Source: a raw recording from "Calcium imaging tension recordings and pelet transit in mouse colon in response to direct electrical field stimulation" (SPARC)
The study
The authors stimulate excised mouse colon electrically to determine the effects on colonic motility, using calcium imaging, tension recording and pellet transit. The whole colon was removed, gently flushed of its contents and perfused with oxygenated Krebs-Ringers at 35 degrees.

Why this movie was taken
It is one of many recordings, made to sample calcium activity in the middle colon in nitrergic neurons, cholinergic neurons or interstitial cells of Cajal while the colon is stimulated. Here GCaMP6f is in nitrergic (nNOS) myenteric neurons; grey is GCaMP, brighter when calcium rises. The proximal colon is stimulated at 20 Hz for 10 s; the imaged field is middle colon. Single widefield view, 20x according to the file name. 479 frames, each the mean of 5 raw frames, about 0.3 s apart, from 0 to about 143 s if 0.060 in the file name is seconds per raw frame. Stimulus onset is not given. The scale is uncertain (1.117 in the file name may be µm per pixel). Averaging hides faster events. Movement and bleaching are not corrected, so tissue shift or focus change can alter brightness. One contrast throughout, gamma 0.8. Nobody chose it for what it shows; it may be uneventful.

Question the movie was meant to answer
Does calcium in nitrergic neurons of the middle colon, or the position of the tissue, change during the recording, and if so when and where?

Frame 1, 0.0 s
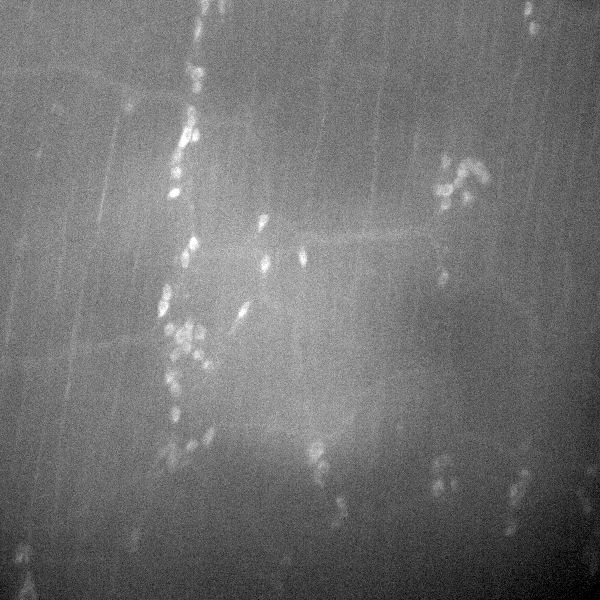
Nitrergic neurons of the myenteric plexus sit here between the circular and longitudinal muscle layers of the middle colon. Many are inhibitory motor neurons and others are descending interneurons. In other work, their firing opens voltage-gated calcium channels, and calcium activates nNOS. The nitric oxide then relaxes smooth muscle, directly and through interstitial cells, restraining contraction and helping the gut ahead of a bolus relax. The experiment drives the proximal colon electrically and asks whether that activity reaches these neurons through descending pathways, with GCaMP6f reporting the calcium rise that accompanies spiking.

The cell bodies form a long chain of ganglia, with separate clusters and a few solitary neurons between them. Faint strands crossing between ganglia are probably internodal bundles carrying axons. The fine parallel lines are probably nitrergic fibres in the circular muscle, which would make the chain's long axis circumferential.

Baseline fluorescence already outlines the neurons, several with a dimmer centre consistent with a nucleus holding less sensor. A few somata in the chain and most solitary cells are brighter, but one frame cannot separate higher calcium from stronger expression; the dim, blurred ganglia toward the field's darker edge may be out of focus. Activity and muscle movement can be judged only from later frames.

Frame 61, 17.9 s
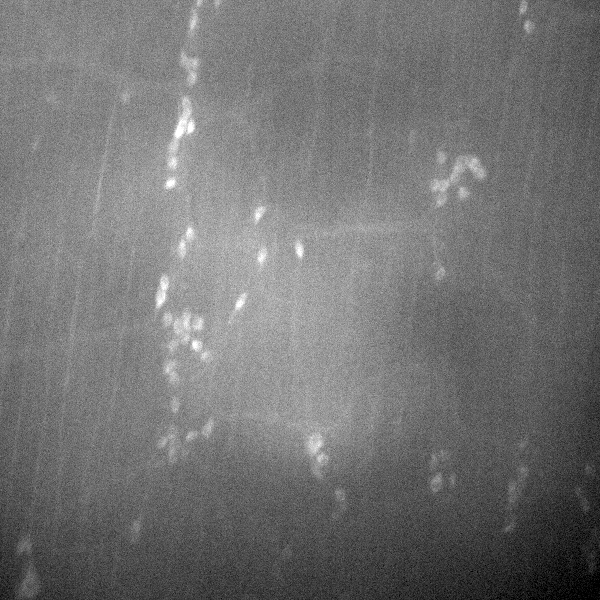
The muscle layers are moving the plexus they enclose in a regular rhythm, while the nitrergic neurons show no shared calcium rise. The main chain is thrown one way along its length at about 2.7, 7.2, 12.0 and 16.5 s and slides back in between, a cycle of roughly 4.5 s. The chain travels further than the ganglia across the field, so the tissue is deforming as well as shifting. This fits recurring circular-muscle contraction and relaxation, if the chain is circumferential, but tugging from contractions elsewhere remains possible. Such movement could be myogenic: in isolated mouse colon, submucosal interstitial cells fire at about 15 cycles per minute and pace the muscle (PMC7806270). It need not reflect the proximal stimulus.

Through these excursions, most somata keep similar brightness, and their flicker accompanies blurring and sharpening as the wall moves through focus. One neuron at the edge of the main cluster brightens from about 17.1 to 18.6 s while its equally sharp neighbours stay steady, so a brief calcium rise in that one cell is likely. Another cluster neuron does the same near 9.3–10 s. Individual nitrergic neurons thus probably fire sparsely, without the network joining in.

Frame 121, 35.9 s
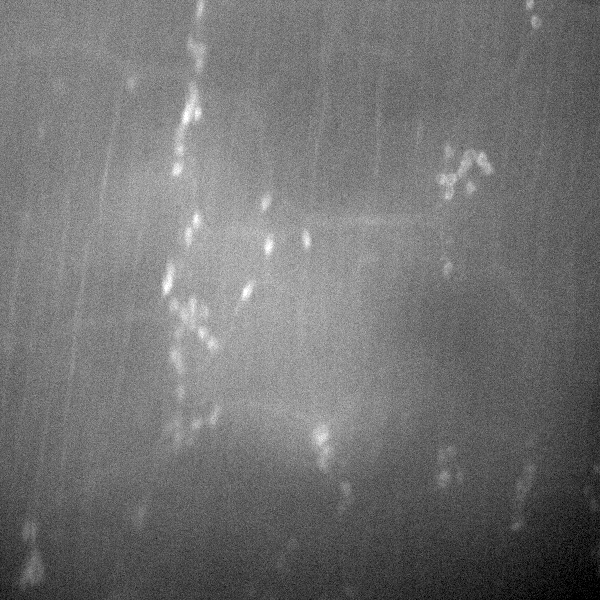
Circular muscle is probably still contracting and relaxing in turn, dragging the plexus back and forth while the nitrergic neurons show no shared calcium rise. The main chain is thrown outward along its length at about 21.2, 25.6, 30.5 and 34.7 s and recovers between strokes, so the cycle of roughly 4.5 s continues and the last stroke is the largest. The far ganglion travels between about a third and half as far, and displacement falls off across the plexus, so the wall is shearing. With no single sustained displacement, this is continuing rhythmic activity rather than a response with a clear onset.

The neuron that stood out in the main cluster fades by 19–20 s, although the cluster is still sharp, as expected of a brief calcium transient. A far-ganglion neuron then brightens from about 19.7 to 22.4 s while most of its neighbours stay dim, another probable single-cell event. At 35.9 s the cluster softens while the far ganglion sharpens, so wall tilt probably explains much of the dimming in the cluster and a nearby solitary cell.

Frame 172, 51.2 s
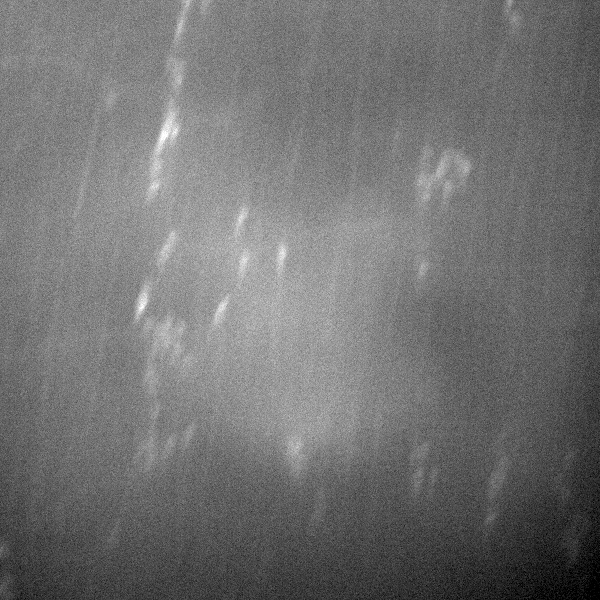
The nitrergic network fires together in this interval, and wall movement nearly stops with it. Calcium starts rising at about 36.5–36.8 s and peaks near 38–39.5 s in the main chain, the far ganglion and the ganglion beyond the chain's lower end; many cells roughly double their signal. The internodal bundles between ganglia also brighten, to well beyond any level that wall position alone had given them, as expected if spikes bring calcium into axons as well as somata. Focus cannot explain this, because neurons differ within one sharp ganglion: some far-ganglion cells more than double and hold for several seconds, others fall back by 40–41 s, and one neighbour does not rise. The solitary cell nearest the far ganglion also stays dim, while a large neuron beyond the chain's lower end stays bright to about 46 s. The response then declines and is gone by about 49–50 s. Other recordings with the same protocol brighten within about a second of this time, so the roughly ten-second response probably follows the proximal stimulus.

The rhythmic excursions disappear from about 38 to 50 s, leaving only a slow drift. Nitric oxide could be restraining the muscle: in proximal mouse colon it suppresses calcium release in interstitial cells and so muscle contraction (PMC6416298). The descending activity that drives these neurons could also quiet the muscle in other ways. From about 50 s the wall moves sideways, and at 51.2 s it starts a fast slide along the chain. That smear makes calcium unreadable here, perhaps at the start of a contraction that follows the inhibition.

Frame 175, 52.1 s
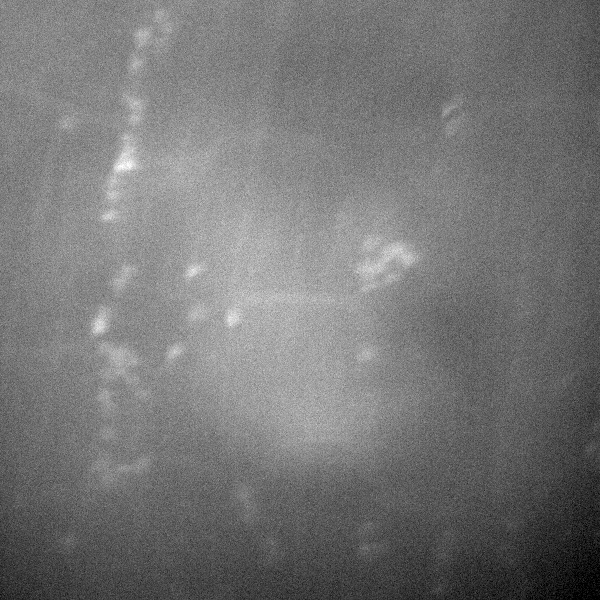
Smooth muscle is now deforming the wall in two directions in quick succession, with no clear calcium change in the nitrergic neurons. Until 51.5 s the plexus moves mainly along the chain. By 51.8 s the motion turns across it, and by 52.1 s most somata look round again, so movement has slowed. The far ganglion travels two to three times as far along the chain's axis as the chain itself, reversing the earlier gradient, and the chain shortens slightly. If the chain is circumferential, circular contraction probably contributes. The sideways drag is nearly uniform, with chain-to-far-ganglion spacing narrowing by only a few percent, so it fits a pull from a neighbouring segment with at most slight local longitudinal shortening. A rebound contraction remains possible but unproven.

Sharper somata in the far ganglion mostly reflect less smear. Fine fibres parallel to the chain fade as motion turns across them, while a crossing strand, probably an internodal bundle, emerges, so neither reports calcium.

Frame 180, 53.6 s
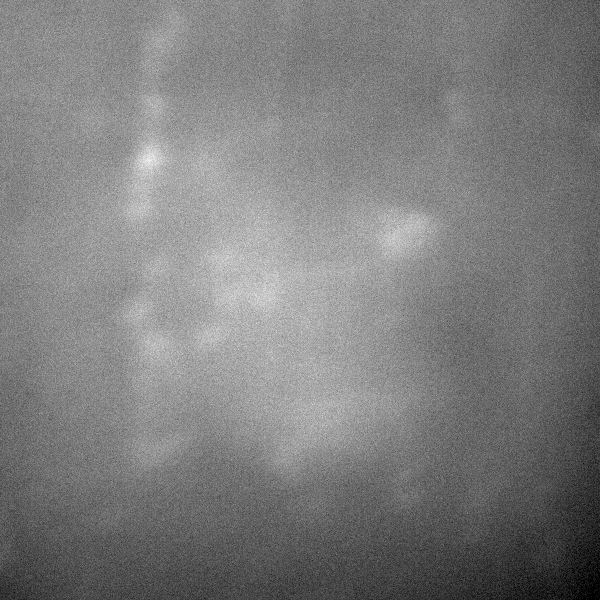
The circular muscle is probably contracting through this patch, while a separate sideways pull lets go and the wall rebounds. Neurons beyond the far ganglion travel along the chain's axis roughly twice as far as that ganglion, and the bright part of the chain hardly moves that way, so tissue between the far ganglion and those neurons shortens by about a tenth; the chain itself shortens by about 5%. This continues as the sideways drag slows, stops near 52.7 s and reverses faster by 53.3–53.6 s. Spacing between chain and far ganglion barely changes, so the sideways motion is mainly transport by a neighbouring segment or the whole tube, weakening the case for local longitudinal shortening.

At the 52.7 s pause, fine fibres parallel to the chain sharpen, supporting a circular-muscle location. From 53.0 s, somata spread into hazy patches as the contracting wall probably leaves focus and motion adds smear. Their dimming therefore cannot be read as falling calcium, and no shared nitrergic rise shows in the clearer views from 52.1 to 53.0 s. The whole field also gains several percent in light, which defocus alone would not add. Contracting tissue packing its fluorescence more densely, or calcium in unresolved fibres, could contribute.

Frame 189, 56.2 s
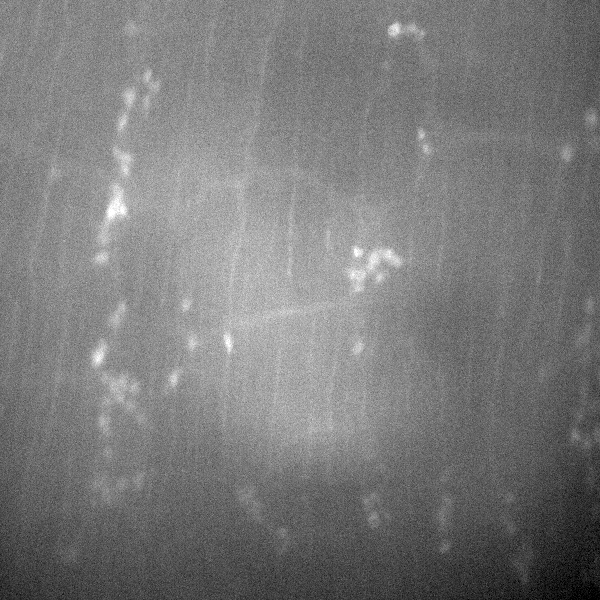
The circular muscle probably holds its contraction, and the wall settles back into focus while the nitrergic neurons show no clear shared calcium rise. Until about 54.4 s, neurons beyond the far ganglion keep moving toward the bright part of the chain, which hardly moves along its axis. After that the pattern changes. Between 55.0 and 55.6 s the whole plexus slides back along the chain with little change in spacing, more like transport by neighbouring muscle than local lengthening. By 56.2 s tissue between the far ganglion and the neurons beyond it is about a sixth shorter than before the contraction, and the chain is roughly a tenth shorter, so local relaxation has not clearly begun. The sideways rebound also ends near 54.4 s and turns back in the direction of the earlier drag, so that pull is returning.

Somata, circular-muscle fibres and the bundle from a solitary neuron to the far ganglion all sharpen together by 56.2 s, which points to recovered focus. That supports reading the earlier dimming as defocus rather than falling calcium, though a modest calcium change could hide beneath it. One far-ganglion neuron stands out beside its sharp neighbours at 56.0–56.2 s, which could be an individual calcium rise or a difference in depth.

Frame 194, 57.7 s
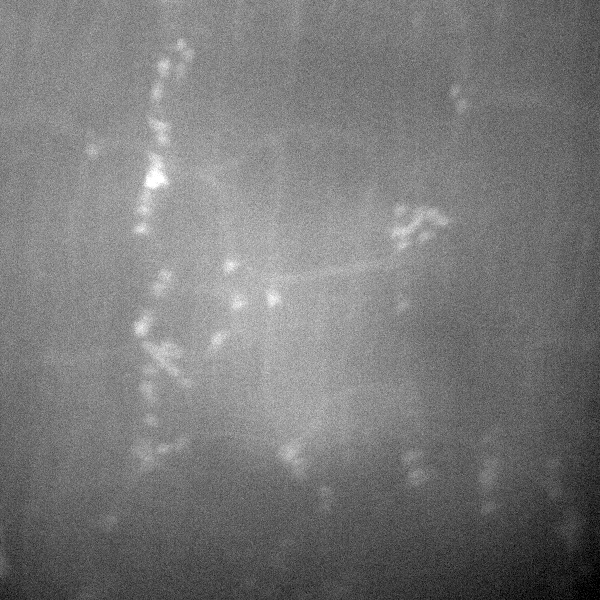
The circular muscle is probably active at slightly different times across this patch, while the sideways pull lets go again and the whole wall recovers about half of that displacement. The main chain slides along its axis first, covering most of its travel by 56.8 s and nearly stopping by 57.4 s. The far ganglion and the neurons beyond it barely follow at first, then move fastest from about 56.8 to 57.7 s and end up travelling further. If the chain is circumferential, that delay fits contraction or relaxation spreading along the colon away from the chain, though a slight twist of the tube could look similar. Spacing along the chain hardly changes, so the chain itself is mainly carried.

The nitrergic neurons show no clear shared calcium rise. Circular-muscle fibres fade while somata round up and a diagonal strand in the lower chain, probably a nerve bundle, emerges. Sideways smear erases such fibres, and focus may also be shifting toward the plexus, so neither change reports calcium. The lower ganglion that brightens has moved into a brighter, sharper region.

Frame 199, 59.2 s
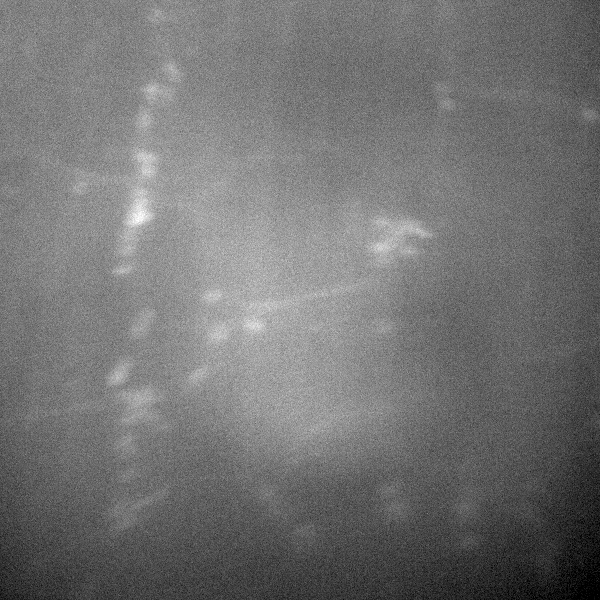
The circular muscle across this patch is probably relaxing, letting the wall lengthen along the chain while a separate sideways pull changes direction. The chain and the gap between the far ganglion and the neurons beyond it each lengthen by about 5–7%, recovering only part of the earlier shortening. The gap starts to open near 58.6 s and the chain follows within about 0.3 s; both are still lengthening at 59.2 s. Chain-to-far-ganglion spacing hardly changes, so this is stretch along one axis. Passive stretch by neighbouring muscle, or the curved wall rolling into flatter view, could look similar.

The sideways recovery stops near 58.3 s, then the drag resumes and carries the chain and far ganglion back together, fastest after 58.6 s, again like transport of the whole wall.

The nitrergic neurons show no clear shared calcium rise. Somata smear along the chain at 58.3 s, when parallel muscle fibres stand out, then across it by 59.2 s, when crossing bundles persist. Their late dimming probably reflects smear and defocus, so whether nitrergic firing drives this relaxation remains open.

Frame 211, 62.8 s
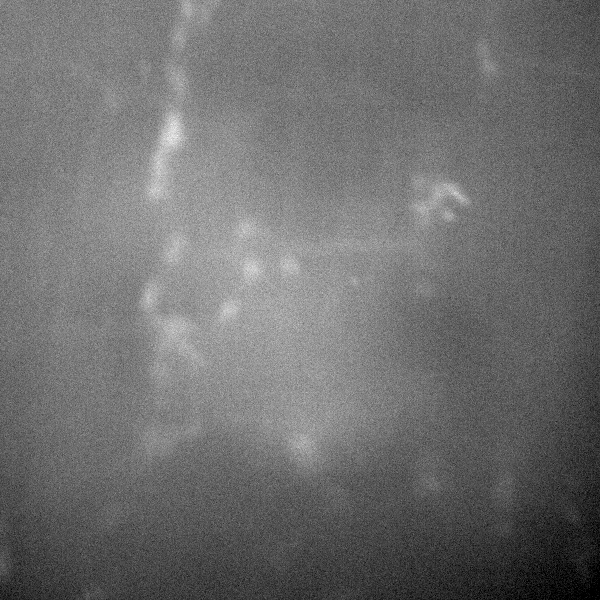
Circular muscle elsewhere around the tube is probably pulling this patch along the chain's axis, with the strip under the chain responding first. The chain accelerates by 61.0 s while the far ganglion has hardly followed. Both then move fast to 61.6 s and turn near 62.2 s, and the chain ends up travelling about twice as far. The bundle joining the solitary neurons' region to the far ganglion swings by about ten degrees, confirming shear within the plexus. The chain nearly keeps its length through the fast stroke, so it is mainly carried rather than locally contracting. By 62.8 s it is sliding back, faster than the far ganglion. As before, the lag fits activity spreading along the colon, or a twist.

The sideways pull reaches its limit around 59.8–60.4 s, then lets go, moving everything back together.

During that pause somata resharpen without a shared calcium rise, supporting smear as the cause of the earlier dimming. Between two adjacent solitary neurons, the brighter one switches by 62.2 s; this could be calcium in one cell or tilt. The softening at 62.8 s is probably defocus.

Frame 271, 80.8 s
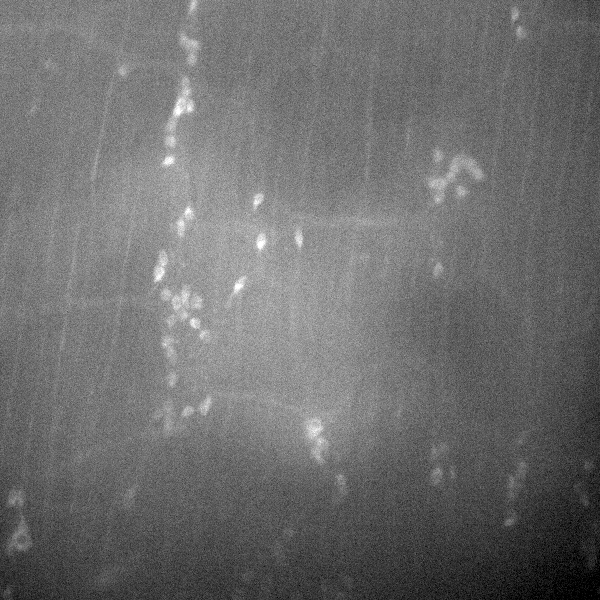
The fast drags have given way to a steadier wall, and the muscle again pulls the plexus rhythmically along the chain's axis while the nitrergic neurons show no shared calcium rise. The chain is thrown outward at about 66.7, 71.5, 76.0 and 80.8 s and slides back in between. That cycle of roughly 4.7 s is close to the one before the collective response, and the last two strokes are larger. The far ganglion usually covers less than half the chain's distance, and the crossing bundle's tilt flattens, so the wall again shears. With chain length and sideways spacing nearly unchanged, this is probably circular-muscle activity.

By 65.8 s somata and circular-muscle fibres resharpen, supporting defocus at 62.8 s. The ganglion beyond the chain's lower end and its connecting bundle sharpen at 71.8, 77.8 and 80.8 s but soften at 74.8 s, tracking wall position rather than calcium.

Single neurons still flare. The neuron at the edge of the main cluster that brightened near 17–18 s does so again from about 71.2 to 73 s, and a far-ganglion neuron brightens from about 71.5 to 73.3 s, each beside steady, sharp neighbours. The two adjacent solitary neurons exchange brightness between 77.8 and 80.8 s, which tilt or depth could also explain.

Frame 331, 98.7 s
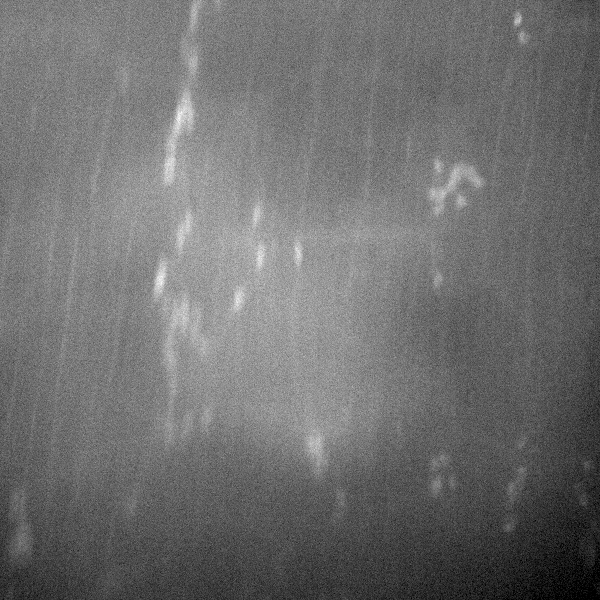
The muscle keeps its rhythm and pulls harder, while the nitrergic neurons show no shared calcium rise. The chain is thrown outward at about 85.6, 90.4 and 94.8 s and again after 98.1 s, and its strokes are now about one and a half times as long as near 76–81 s. Each outward stroke takes about 1.5–2 s and each return about 3 s. The far ganglion moves less than half as far. It turns back from each outward stroke about 0.6–1.2 s after the chain, so for short spells the two move in opposite directions. One rigid drag cannot explain that; circular-muscle activity reaching the two places at different times could, as could twisting of the tube. At 98.7 s chain somata streak along the axis while far-ganglion cells stay distinct, so the chain is moving faster at that moment.

The swap in brightness between two adjacent solitary neurons now looks mainly optical: the one nearer the crossing bundle gains on its neighbour when the chain is displaced at 83.8 and 92.7 s, and loses at 86.8 and 89.7 s. The ganglion beyond the chain's lower end likewise follows wall position. For that pair, individual calcium activity is therefore less likely.

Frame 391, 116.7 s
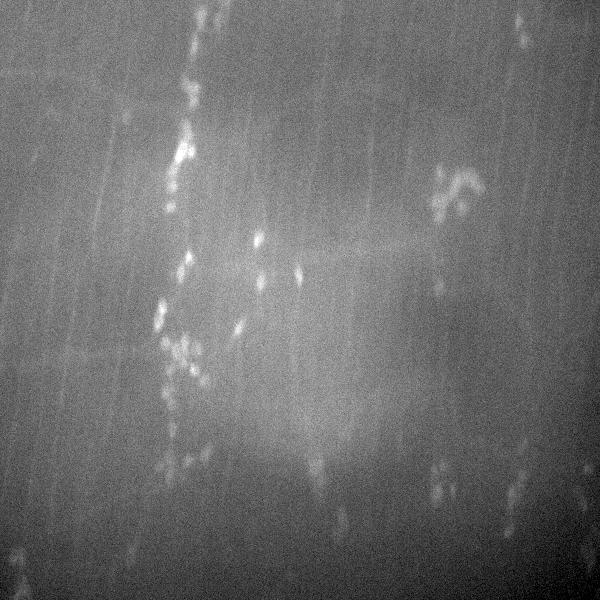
The muscle keeps a repeating drag on the plexus, and the nitrergic neurons still show no shared calcium rise. The chain is thrown outward at about 99.6, 104.1, 109.2 and 113.7 s, so the cycle is still roughly 4.5–5 s, probably circular muscle. The stroke at 104.1 s is the longest here. The chain usually turns first or together with the far ganglion, which travels about a third to half as far, so the order seen near 60 s broadly persists.

Ganglia on the chain's other side travel further still, so displacement grows steadily along the presumed long axis. The crossing bundle swings with this shear.

The ganglion beyond the chain's lower end brightens at 104.7 and 113.7 s and fades as the chain returns, while the paired solitary neurons again exchange brightness with position, supporting focus rather than calcium. Single cells behave differently in the far ganglion: one neuron brightens near 105–106 s and the one beside it from about 107.4 to 109.5 s, while neighbours stay steady, so sparse individual firing is likely.

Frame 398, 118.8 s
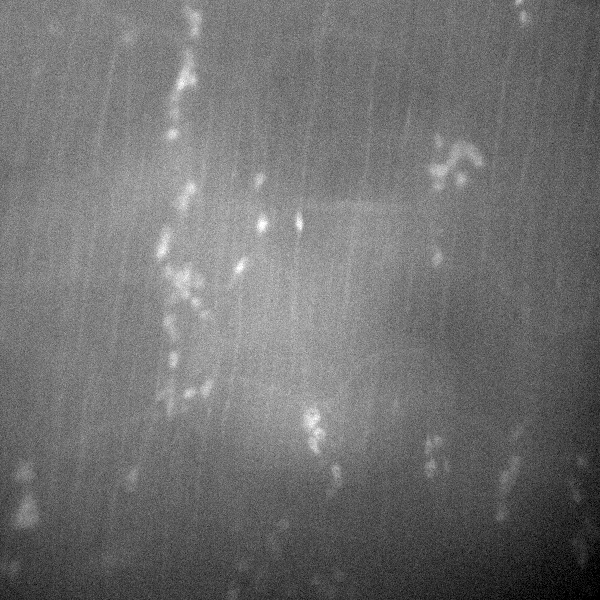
The muscle pulls the plexus outward again in one quick stroke, with the strip under the main chain leading. Just before it, the chain is nearly still while the far ganglion finishes moving the opposite way. The chain then streaks along its axis by 117.3 s, covers most of its travel by 117.9 s and stalls near 118.5 s, while the solitary neurons and far ganglion catch up later and travel less, the far ganglion about half as far. The crossing bundle swings with this shear, and chain length barely changes, so circular-muscle pull from elsewhere around the tube, or a twist, remains likely.

This outward excursion comes about five seconds after the one at 113.7 s, in keeping with the established rhythm.

The nitrergic neurons show no shared calcium rise. The ganglion beyond the chain's lower end sharpens as the upper chain softens, and the paired solitary neurons exchange brightness, which again fits tilt through focus.

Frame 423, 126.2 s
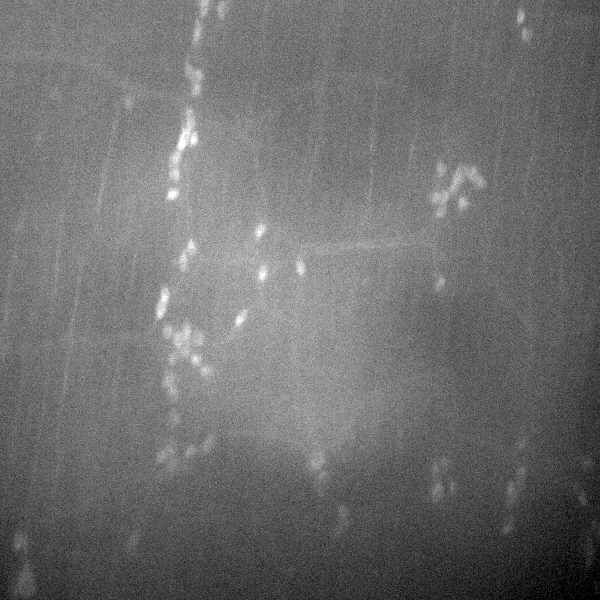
The muscle keeps working in a sawtooth rhythm, probably quick contraction followed by slower recovery. The chain slides back along its axis through 121.2 s, is thrown outward past its starting position by 122.7 s, then recovers slowly at first and faster to 126.2 s. With outward excursions near 113.7, 118.5 and 123.0 s, the cycle is about 4.5–5 s. Interstitial-cell pacing could produce such repetition, but movement alone cannot identify the pacemaker.

The chain leads again: it is well into its return by 120.0 s while the far ganglion has hardly begun, and is returning by 123.9 s while that ganglion still sits at its outward limit. The ganglion moves about half as far overall.

The nitrergic neurons show no shared calcium rise. Crossing bundles emerge, and the ganglion beyond the chain's lower end fades, at 121.2 and 126.2 s alike, tracking wall position. Even then the bundles stay much dimmer than at 38–39 s, so wall position does not account for the earlier collective response. One neuron in the ganglion beyond the chain's lower end brightens sharply near 119.7–120.9 s as the larger cell beside it changes little, a probable single-cell calcium transient.

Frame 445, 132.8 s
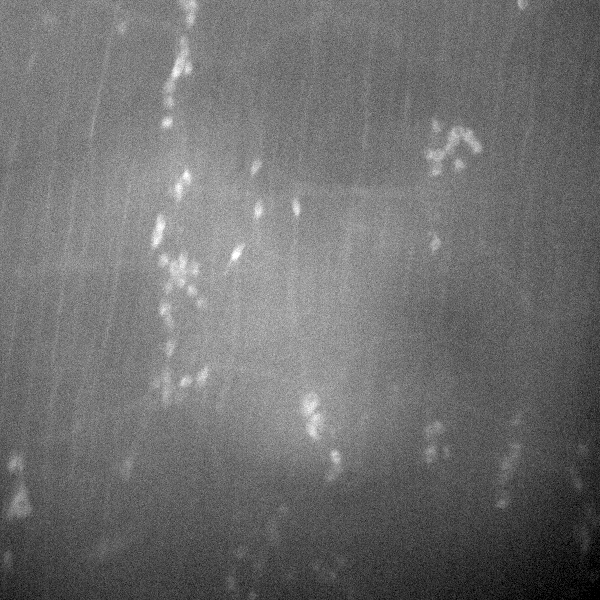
The muscle repeats its sawtooth pull, which strengthens the case for a regular rhythm of about 4.5–5 s. The chain is thrown outward by 127.4 s, slides back slowly at first and then faster to 130.7 s, and is thrown out again. At 131.6 s its somata streak along the axis mid-stroke, and they are round again by 132.8 s. Quick contraction followed by slower relaxation fits, probably in circular muscle elsewhere around the tube, because spacing within the chain hardly changes.

The strip under the chain still leads. The far ganglion turns back about 0.3 s after the chain, near 128.1 s, and does most of its last outward travel after 131.6 s, when the chain is already well out. Overall it moves about half as far.

The nitrergic neurons show no shared calcium rise across either stroke. Crossing bundles return at 130.7 s and fade by 132.8 s, while the ganglion beyond the chain's lower end brightens on outward strokes, both again following wall position. Nitrergic firing therefore shows no visible locking to this rhythm, though brief spikes could be missed.

